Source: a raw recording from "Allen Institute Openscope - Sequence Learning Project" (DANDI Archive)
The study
Head-fixed mice on a running wheel passively watch three 2 s natural movie clips (A, B, C) while two-photon microscopy images four visual cortical areas at two depths each. Random-order sessions come before and after training sessions, which repeat A-B-C for 50 min, then give 20 min of random order.

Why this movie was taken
It is one of many recordings, an excerpt 48 min into a training session (repeats 481-491 of 500; one earlier training session on record). Awake male mouse 703100, 136 days old, Cux2-CreERT2;Camk2a-tTA;Ai93(GCaMP6f); primary visual cortex (V1), 279 µm deep. GCaMP6f in upper-layer excitatory neurons brightens when a cell fires. Left: fluorescence, fixed contrast. Right: same field as dF/F against each pixel's median in this clip, black 0% to white +59%, so steady brightness is removed; flickering speckle is noise. 161 frames over 59.58 s, about 0.37 s apart, each averaging 4 raw frames; smoothed, motion-corrected, 1.18 µm pixels; possibly rotated or mirrored. Clips run back to back: A starts at -1.2 s and about every 6 s after (4.8, 10.8 ... 58.9), B from 0.8 s, C from 2.8 s. Mean running speed per 3 s is 11-23 cm/s. No grey screen or order change is listed.

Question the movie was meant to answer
Do V1 neurons show activity related to the clips or their learned order, and which cells, when?

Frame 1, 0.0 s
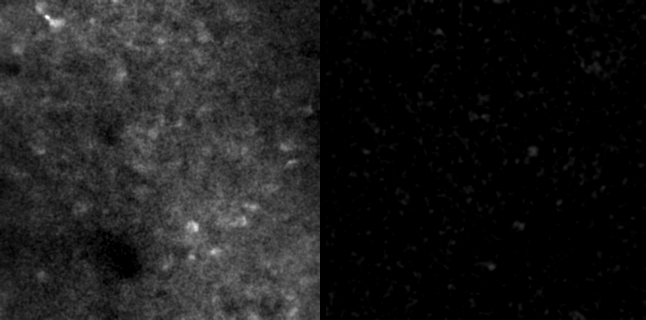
The tissue is layer 2/3 of primary visual cortex in a running mouse, where Cux2-lineage excitatory neurons carry GCaMP6f. These pyramidal cells combine input relayed from the thalamus through layer 4 with recurrent, feedback and running-related input, while unlabelled inhibitory neurons are known to keep their firing sparse. Spikes open calcium channels, and calcium binding brightens GCaMP6f within a fraction of a second. It then fades over roughly half a second to a second, so each signal is a delayed, blurred report of firing. After hundreds of A-B-C repeats, the experiment asks whether particular cells fire at a fixed point in a clip, and whether learned order shapes that firing.

The network is quiet now, 1.2 s into clip A. Only a few cell-body-sized spots in the lower central part of the tissue rise weakly above their own medians, probably small or decaying transients. One is the conspicuous round neuron low in the field, about 12% above its median. The intense streak near a corner shows no change. Their high raw brightness therefore mostly reflects resting calcium or indicator level rather than a burst now. Diffuse glow comes from neuropil, and the dark gaps are probably blood vessels. One frame cannot link any cell to clip A.

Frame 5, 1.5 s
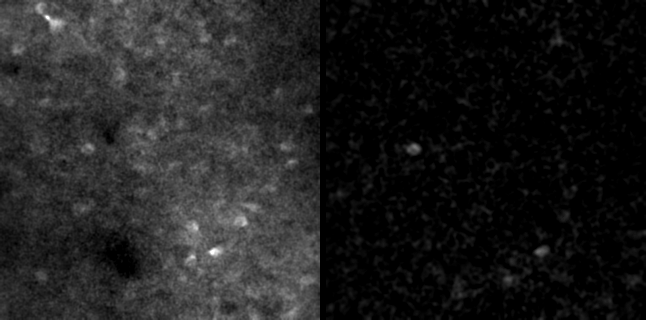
Individual layer 2/3 neurons are probably firing in brief, scattered bursts as clip A gives way to clip B, while most of their neighbours stay near baseline. Late in A, one neuron in the upper tissue and another beside the small dark gap left of centre brighten together, and both have largely faded about 0.4 s later. A lower neuron peaks around the A-to-B switch and then declines. By now, 0.7 s into B, the neuron beside the gap is bright again, and a compact bright cell near the round one is starting to rise.

The glow between cells also climbs by a few percent from 0.7 to 1.5 s, which makes the background speckle denser. The cells stay in register, so this is probably summed activity in dendrites, axons and out-of-focus neurons as B begins to drive the network, rather than tissue moving with running.

Such staggered activity would fit neurons picking out different features of the clips, but running or spontaneous input could produce it too. Only recurrence at the same clip time would support tuning, and order learning cannot be judged yet.

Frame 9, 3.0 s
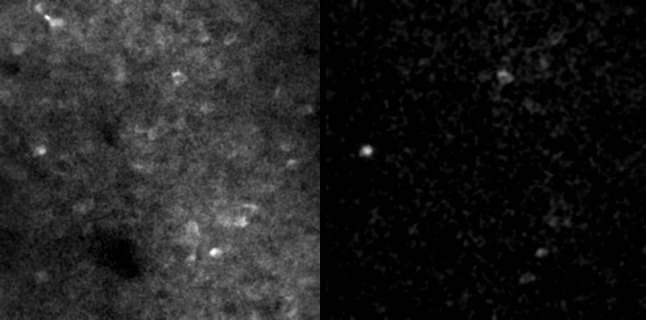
A strong burst in one neuron stands out against brief, scattered firing during clip B. The compact bright cell low in the field, already rising at 1.5 s, surges past the dF/F ceiling by 1.9 s, about 1.1 s into B, and then fades over roughly a second. That course fits several closely spaced spikes followed by calcium clearance and GCaMP6f unbinding.

Around its peak, neurons in the upper tissue, near the lower edge and right of the small gap also brighten. Most fade within a frame or two, as expected for one or a few spikes. The neuropil glow stays above its mid-A level throughout B, so the network as a whole is probably more active than at the start.

At 3.0 s a different neuron near the left margin brightens, with a weaker ring-shaped cell above centre, its dim middle probably the indicator-poor nucleus. This is only 0.2 s into C, so late B could equally drive them. Recurrence near 7.9 s (compact cell) and 9.0 s (left cell) would support clip tuning, though not order learning.

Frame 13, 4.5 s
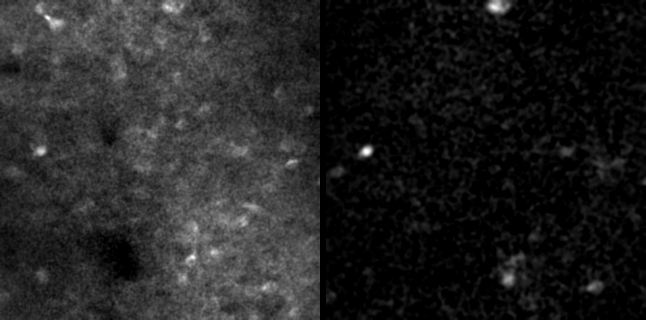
Different layer 2/3 neurons take turns firing through clip C, so the active group is largely replaced within about a second, while the neuropil glow climbs to its highest level so far near 3.7 s. A neuron near the right margin gives the strongest response: it jumps past the dF/F ceiling by 3.4 s, 0.6 s into C, stays high at 3.7 s, then fades by 4.5 s. A spike burst followed by calcium clearance would produce that course. A neuron above the large dark gap follows a similar but weaker course. Two cells above centre are active next, around 3.7-4.1 s, then one below the compact cell at 4.1-4.5 s. A cell at the top edge lights up only at 4.5 s, 1.7 s into C; the other cells hold their positions, so it probably fired then.

The left-margin neuron fades by 3.7 s and fires again at 4.5 s. Two events in one clip could reflect two effective image features, or firing unrelated to C. Clip locking predicts recurrence of the right-margin cell near 9.4 s and the left cell near both 9.0 and 10.5 s.

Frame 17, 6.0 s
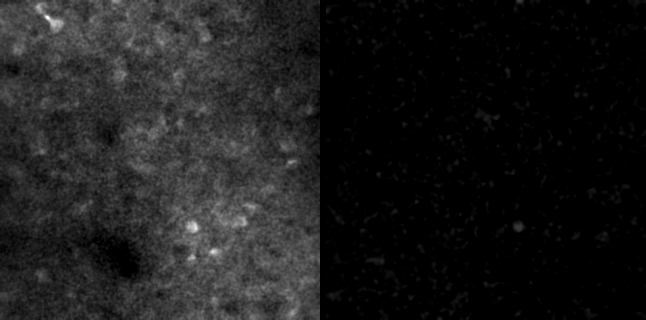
The local network falls nearly silent early in clip A, as late-C activity decays and few layer 2/3 neurons replace it. The left-margin neuron dims steadily from its 4.5 s burst to near baseline by 5.6 s, as expected for calcium clearance and GCaMP6f unbinding. The neuron below the compact cell fades similarly, and the top-edge cell loses most of its signal within one frame, as after a very small burst. The compact cell and a small neighbour below the round neuron brighten modestly at 4.8 s, too near A's onset to be a response to A, and are down by 5.2 s. The round neuron itself rises at 5.2 s, dips, and is weakly up again at 6.0 s, so at most a few spikes.

The lull falls at the same point in A as the quiet at 0.0 s. The neuropil glow drops by about 4% with it, everywhere in proportion to local brightness and without any shift or blur of the cells. Activity in axons, dendrites and out-of-focus cells has therefore probably fallen too. Perhaps A's images drive this region weakly, or C leaves it adapted or inhibited, but two passes are weak evidence.

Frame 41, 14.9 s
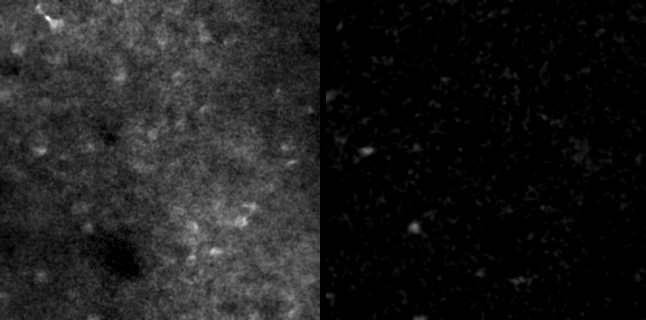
The round neuron gives the strongest response of this interval, and it falls in clip B. It rises from 7.1 s, saturates near 8.2 s, 1.4 s into B, and fades by 9.7 s, then fires again more briefly at 11.2 s, 0.4 s into A. The second event matches its 5.2 s signal, but one clip moment cannot explain both.

The left-margin neuron is a good candidate for a clip-locked response. It is bright at 8.9 s, dimmer at 9.7 s, bright again at 10.4 s and back near baseline by 11.2 s, repeating its earlier pair of events in C. At 14.9 s it is active once more, though weakly. GCaMP6f's delay makes late-B images a plausible trigger for the first event. Anticipation of C is also possible, but a fixed order cannot separate the two.

Two cells above the large dark gap divide C between them. The upper one fires at 9.3 s, 0.5 s into C, as at 3.4 s, and the lower one peaks at 10.4 s, late in C, with a weak signal at 14.9 s. The right-margin cell gives no strong signal at 9.7 s, so it may respond only on some trials.

At 11.9 s the network is again nearly silent except for one neuron, and the glow is low until B, strengthening the A lull.

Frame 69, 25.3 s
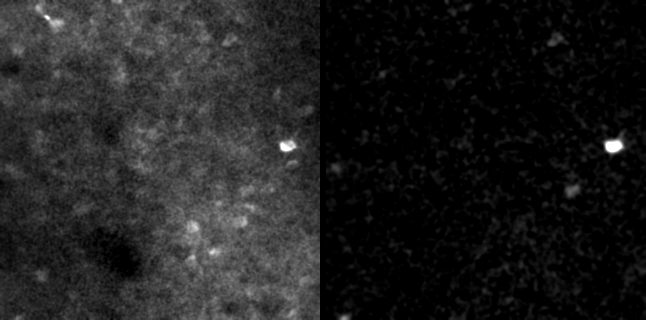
The left-margin neuron again fires around clip C. It is near baseline late in B at 20.1 s, bright at 20.9-21.2 s as C begins, dimmer at 21.6-22.0 s, bright again at 22.3 s and fading by 23.1 s, closely matching its 8.9/10.4 s pair, although the C pass from 14.8 s drew only a weak signal. GCaMP6f needs time to rise, so the first event probably began with late-B images, or with anticipation of C.

Other cells repeat too. The lower neuron above the large dark gap peaks at 16.4 s, 1.6 s into C, as at 10.4 s. The round neuron bursts by 23.1 s and fades through 24.9 s. With similar timing at 5.2 and 11.2 s, it may prefer the C-to-A switch or early A. An upper neuron bursts strongly at 21.6 s without an earlier match.

Another right-margin neuron, about 20 µm from the one active at 3.4 s, exceeds the dF/F ceiling at 25.3 s, 0.5 s into B, after only weaker signals at 19.0-19.7 s.

The A lull persists across the tissue. Glow falls in A at 17.5-19 s, rises through B and peaks late in C and at the C-to-A switch, then drops again by 23.5 s although several neurons stay active. Repeat-locked firing supports visual drive, but not yet learned order.

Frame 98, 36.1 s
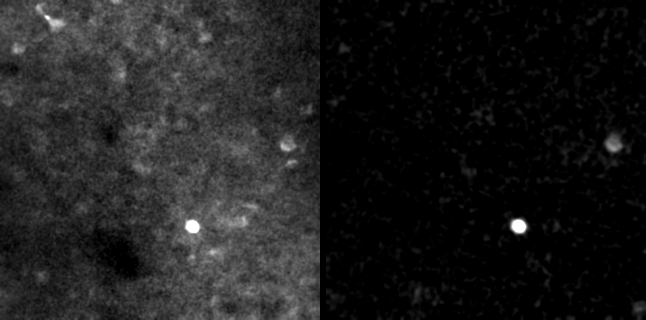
A brief synchronous burst sweeps the local network at 26.8 s, as B gives way to C. About 18 cell bodies are bright at once, against a usual two or so, and the glow is the highest so far. The bright neuron near a corner, flat until now, saturates and fills thin radiating processes, showing it to be a whole neuron with dendrites; back-propagating spikes probably open dendritic calcium channels. Its neighbours fade within a second, but it stays raised until about 35 s, so it either kept firing or cleared calcium slowly. A neuron near the right side bursts at 26.8 s and again at 28.7 s, when its processes also light up. No earlier B-to-C switch did this, so the images alone cannot explain it; recurrent excitation or arousal might.

The round neuron supports an early-A preference. It fires at 29.0 s and again by 35.0 s, 0.2 s into A, exceeds the dF/F ceiling and remains bright now, though it also fires in B at 26.4 and 31.3 s.

Three different right-margin cells are now distinct: the one from 25.3 s, strong at 30.2 s and rising now in A; the one from 3.4 s, silent here; and one closer to the edge, strong at 32.8-33.9 s. The left-margin neuron skips both C passes, while other left-side cells fire at 33.9 and 34.6 s. The top-edge cell fires at 34.6 s, late in C, as at 4.5 s.

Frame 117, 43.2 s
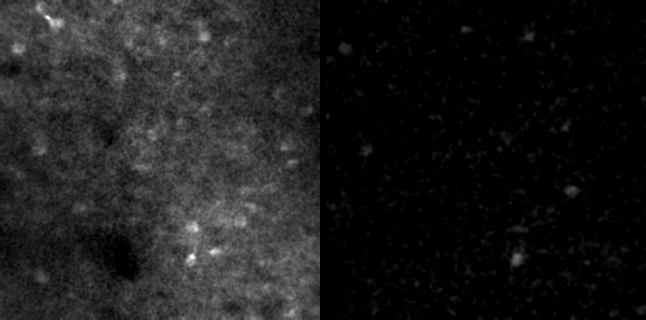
Layer 2/3 neurons keep taking turns in sparse bursts, and the same images reproduce some responses but not others. The round neuron, saturated at 36.1 s, fades through 38.4 s and is only weakly active at 42.1 s, near the matching point of the next repeat. The right-margin neurons also show no strong signal at 42.1 or 43.2 s. Varying recurrent input, inhibition or brain state could weaken these responses.

Two upper neurons burst late in B at 38.4 s; one stays raised until about 41.7 s. The pair above the large dark gap fires in order: the upper cell peaks at 39.5 s, 0.7 s into C, and the lower cell at 40.2 s, 1.4 s into C. Both match their earlier clip times. The left-margin neuron returns at C's onset, 39.1 s, but also fires at 42.8 s, outside C.

The small cell below the round neuron exceeds the dF/F ceiling at 40.6-41.3 s, so its spikes began before A. It is rising again at 43.2 s. The compact cell peaks modestly at 38.0 s, 1.2 s into B, close to its clip time at 2.2, 13.8 and 20.1 s, which suggests a weak mid-to-late-B preference. The glow falls again during A. This fits visual drive of variable strength, not specifically order learning.

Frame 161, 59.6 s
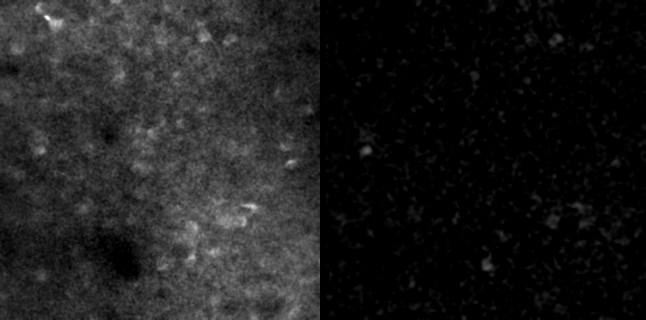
A sparse group of neurons gathers around each clip C, then the network falls quiet in A. The small cell below the round neuron and the compact cell burst together at 43.6-44.4 s, in B. Near the C onset at 44.8 s, the neuron closest to the right edge fires, as at 32.8 and 38.7 s. A central neuron bursts strongly at 52.1 s and again, with a neighbour, late in B at 56.2-57.0 s.

The right-margin neuron from 3.4 s exceeds the dF/F ceiling at 57.3 s, 0.5 s into C, and fades by 58.8 s. Its two strong responses, 54 s apart, share a clip time, so it is probably a C-preferring cell that responds on only some repeats. At its peak a thin process running from its cell body also brightens, probably a dendrite where back-propagating spikes open calcium channels.

The left-margin neuron fires in all three C passes. It peaks twice, at 51.0 and 52.5 s, as in earlier cycles, but is stronger early in C from 45.1 s and stays bright from 57.3 to 59.2 s. C preference holds, while the two-peak timing is variable. The round neuron responds weakly early in A at 47.3 s and not at 53.6 or 59.6 s, so that preference is unreliable. Repeated C activity supports visual drive, but this fixed order cannot separate it from learned anticipation.

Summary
Layer 2/3 pyramidal neurons in V1 combine relayed visual input with recurrent, feedback and running-related input, and known inhibition keeps their firing sparse. GCaMP6f reports bursts late and blurred, and often misses single spikes in this mouse line (PMC8060029). Here a few neurons at a time took turns bursting over nearly ten A-B-C cycles. About four cell bodies were bright per frame in C, but only about one in mid-to-late A. The glow between cells followed the same cycle every time, low from mid-A into the start of B and about 4% higher through C; clip timing accounts for roughly two thirds of its variation. It scales with tissue brightness and cells stay in register, so summed neural activity explains it better than movement. One synchronous burst at 26.8 s broke this sparse pattern.

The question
Clip-related activity is clearly present. The left-margin neuron fired in eight of ten C clips. A neuron above the large dark gap fired 0.3-1.1 s into C in six, with its lower neighbour later in C on some passes. A faint neuron between the two dark gaps fired near 1 s into C in eight. An upper neuron fired within about 0.5 s of B's onset in seven, and the round neuron just after A's onset in six, though it also burst in B. The right-margin neuron of 3.4 and 57.3 s fired early in C only twice. Variable gain at precise movie times is known in V1 (PMC8397750). Learned order is not answered: anticipation cannot be separated from the images just shown. In a random-order minute from the same mouse a week later, the glow was lowest on grey and highest late in C, so high activity in C probably does not need the fixed order. The same cells in random order, before and after training, would test this.

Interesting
1. The A lull could mean weak drive by A's images, or adaptation or inhibition left by C. In the random-order minute A gave less glow after C than after A or B, but only three passes followed C and the baseline drifted. Confidence in the lull is high, in its cause low. A after each other clip, many times, would decide.

2. At 26.8 s about 18 cells brightened together. A corner neuron filled its dendrites and stayed bright for about 8 s, and another neuron showed processes at 28.7 s. Recurrent excitation or arousal might explain it. Epileptiform events occurred in one of seven mice of this line, but they recur several times a minute (PMC5604087), unlike this one. The event is certain, its cause a guess. Pupil, running and field-potential traces would help.

3. The small cell below the round neuron brightens about one frame earlier near 4.8, 10.8 and 22.7 s. They might respond to successive images or belong to a local sequence. Confidence is low to moderate, because three pairs at 0.37 s sampling are few. Faster imaging over all 500 repeats would test this.

4. The round neuron is nearly silent from about 12 to 23 s, active through about 38 s, then mostly weak, while its small neighbour bursts at about 39-46 s. Excitability or inhibition may drift over tens of seconds despite identical images; the pattern is fairly clear, the cause a guess.

